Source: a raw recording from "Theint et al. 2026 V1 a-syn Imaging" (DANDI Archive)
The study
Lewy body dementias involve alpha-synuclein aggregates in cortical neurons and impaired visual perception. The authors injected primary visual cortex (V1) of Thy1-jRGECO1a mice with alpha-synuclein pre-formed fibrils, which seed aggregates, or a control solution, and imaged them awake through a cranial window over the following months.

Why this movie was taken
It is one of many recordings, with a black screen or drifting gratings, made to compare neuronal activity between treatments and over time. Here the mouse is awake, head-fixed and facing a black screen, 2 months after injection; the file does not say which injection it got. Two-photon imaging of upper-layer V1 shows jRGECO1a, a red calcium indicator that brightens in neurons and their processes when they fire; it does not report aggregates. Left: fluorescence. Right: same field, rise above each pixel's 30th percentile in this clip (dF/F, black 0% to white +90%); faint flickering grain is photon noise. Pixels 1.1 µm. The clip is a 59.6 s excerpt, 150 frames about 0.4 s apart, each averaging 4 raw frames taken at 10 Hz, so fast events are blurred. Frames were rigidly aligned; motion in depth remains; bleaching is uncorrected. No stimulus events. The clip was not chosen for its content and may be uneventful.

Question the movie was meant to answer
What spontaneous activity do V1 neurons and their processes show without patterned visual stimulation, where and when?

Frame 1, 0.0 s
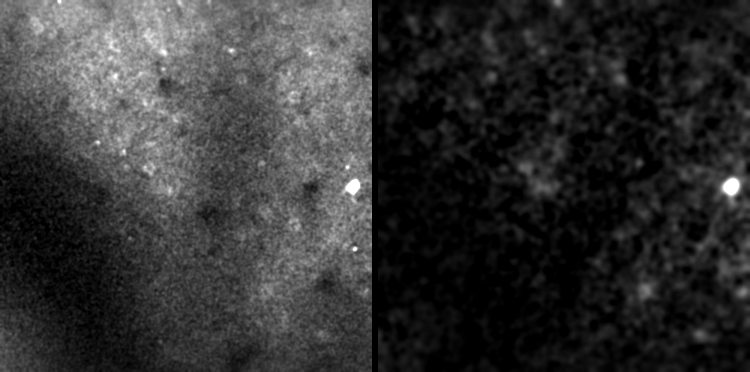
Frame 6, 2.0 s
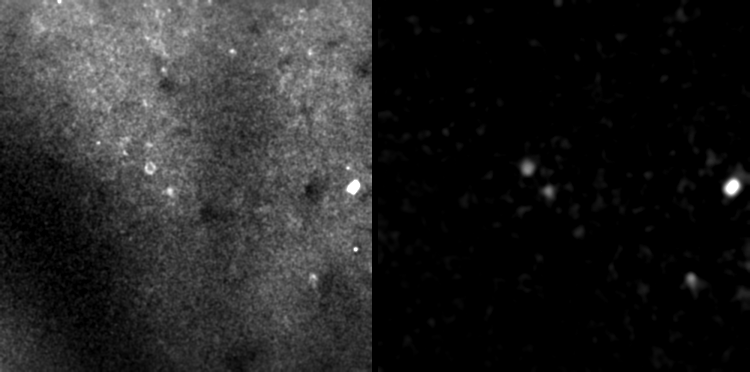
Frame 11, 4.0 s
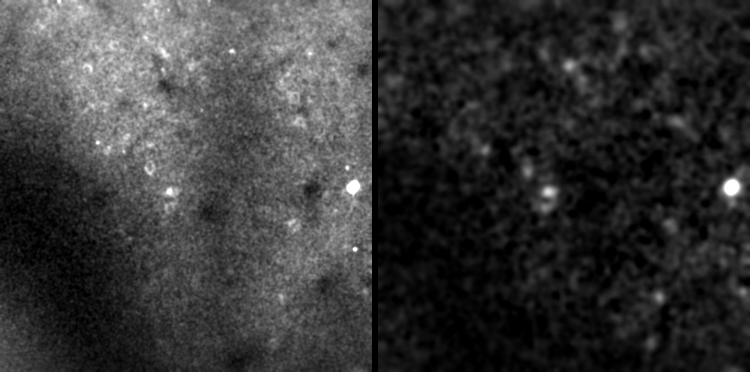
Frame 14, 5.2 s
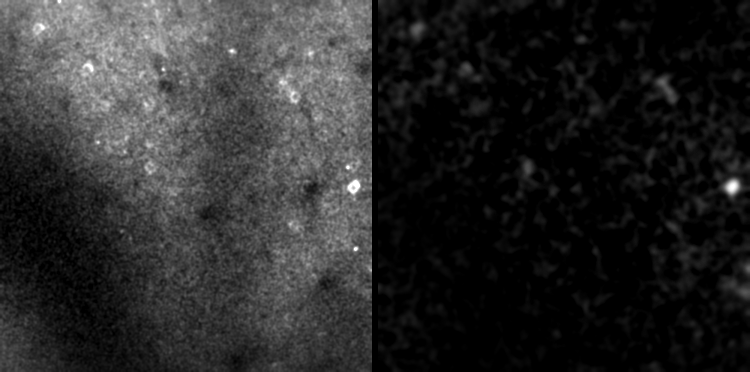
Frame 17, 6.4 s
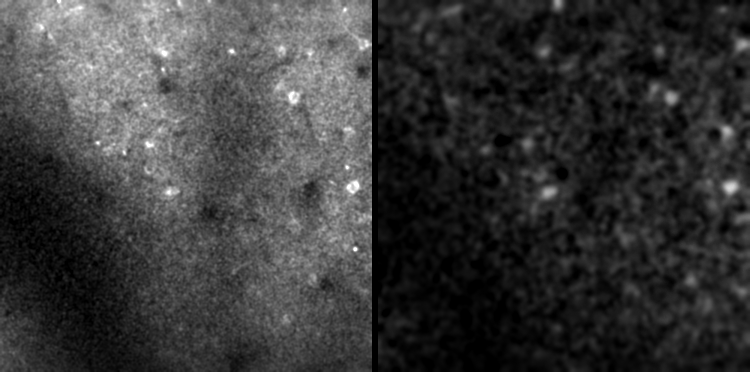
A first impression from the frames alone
One neuron holds high calcium for about 8 s, independent of network lulls, then recovers. Seen: the cell exceeds the +90% ceiling from the first frame to about 4-5 s. It falls stepwise, rebounds at 8.8 s and is near background at 10.0 s. At 2.0 and 3.2 s the mesh is almost black while this cell stays above the ceiling, so it is decoupled from the shared drive. Its nucleus reappears as a dark centre as it dims, and a small rise at the same spot at 11.6 s suggests the tendency to fire had not fully ended. Known: the Thy1-jRGECO1a signal halves in 0.11-0.18 s (PMC6181368), so seconds of elevation need repeated firing or slow calcium handling. Inference: sustained bursting, an unusual cell type, or transient hyperexcitability. Its onset precedes the clip, so the true duration is longer. The treatment is unknown, so no disease link can be made.

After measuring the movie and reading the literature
One V1 neuron stays bright for eight seconds
One mouse visual-cortex neuron was bright with calcium for at least 8 s as the clip opened, most likely from repeated firing; the same cell had a shorter long run in a second movie, and 3 of 124 sites in one other mouse lasted as long.

What could not be tested comes first. Spikes, cell type, treatment, aggregates and onset are all missing, and the firing test on unclipped light is weaker than on the clipped soma.

The observation is real for one cell of 69 active sites. A soma near the right edge opens the clip saturated over 97-100% of its area and stays above half its later event height for 8 s. Focus, drift and edge do not explain it: adjacent puncta hold steady, residual motion is at most 0.4 px and the outline is fixed.

Three parts of the description need correcting. The flat top is a display ceiling; unclipped light around the soma shows a peak, a dip, a second rise near 4 s, then smaller peaks. The cell is not independent of the lull: it dips with the field, correlating at 0.66 after detrending in the first 10 s, though raw correlations are weak and later ones absent. And it does not fall quiet, but fires again to the end.

Why does it stay bright? Three isolated events of the same cell halve in about 0.3 s; three falls in or after the episode halve in 0.46-0.69 s. At those rates one burst cannot last 8 s. The halo also rises again mid-episode, and one smooth decay fits poorly. Repeated firing is therefore the best reading. But on the halo new input is required in 10 of 18 bins at a 0.5 s decay constant, and in only 3-4 at 2-3 s. Some slowing of clearance during the episode is not excluded.

How unusual is it? Runs of at least 4 s appear at 18 of 519 sites in 4 of 5 other movies when one-frame gaps are bridged, 4 of 519 when not. The same cell supplies one, in the gratings movie. Runs of 7 s or more appear at 3 of 519, all in one mouse, rec_16235917. So its length is rare but matched; I do not claim it is common, nor normal in control mice.

Could processing have made it? Averaging four raw frames blurs separate bursts together, clipping flattens them, and the excerpt cuts off the onset; these shape the plateau's appearance and duration, but cannot create a rise in one soma. Rigid alignment is excluded by the puncta. The 30th-percentile baseline affects only dF/F values, not raw brightness.

The record does not mention such events; the preprint was unreadable. The nearest paper opened, PMC8643497, reports more frequent transients with unchanged decay after striatal fibrils. What is left as new is one instance of sustained activity: genuine, probably ordinary.

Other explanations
1. Slow calcium clearance during the episode, alone or added to firing, about 8%. For: a tail of 15-30 raw units to 14 s, decays of 0.46-0.69 s instead of about 0.3 s, few inputs needed if tau is 2-3 s. Against: the soma falls by 55-68% of its rise in 0.8 s inside and just after the episode; halo rises mid-episode.
2. Pathological hyperexcitability, synuclein-linked or not, about 6%. For: longest run of its clip, and the cell repeats. Against: nothing decisive; one other mouse has longer runs, but its treatment is equally unknown. Untested.
3. Unusual cell type, about 5%. For: second of 69 sites in time above 30%. Against: rank 14 after frame 31; Thy1 lines mostly label projection neurons (established knowledge). Untested, no marker.
4. Focus, drift or registration, about 1%. Against: steady puncta, sub-pixel motion, fixed outline.

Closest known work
Nearest opened: PMC8643497 (passages): awake two-photon imaging of S1, 9 months after striatal fibrils; transients more frequent and larger, kinetics unchanged; cites a transgenic study with slower decay. Differs in region, route, age and indicator (GCaMP6s); no long single-cell run in the passages read.
PMC6181368 (opened, passages): same type of Thy1-jRGECO1a mouse; half-decay 110-180 ms by line, no nuclear filling, lysosomal accumulation (may explain steady puncta). No multi-second spontaneous run in the passages read.
PMC7459331 (opened, passages): about 5% of auditory L2/3 neurons give prolonged bursts to trained sounds, but of 100-200 ms.
Not opened, openings only: PMC8376248, PMC11733020.
Left as new: only this one instance and its minimum duration; no paper I opened gives the same duration.

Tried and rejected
Halo-to-soma regression over all unclipped frames was noisy (r=0.59); a ratio over 22 large events was used instead. One-pole input test: strong on the clipped soma, weaker on the unclipped halo, and dependent on tau, so the claim was narrowed. Optical cause of the 2-3.2 s lull: five puncta kept their contrast (-1% to +6%) while surroundings fell 9-15%, but two fell with their surroundings (-11%, -13%), so a partly optical dimming remains possible. One-month movie: fields match poorly (r=0.15), cell not found, so not tested. Could not be run: raw 10 Hz before frame 1549, spike recording, cell marker, aggregate stain, treatment comparison. Display ceilings differ between movies, so counts across movies are approximate.

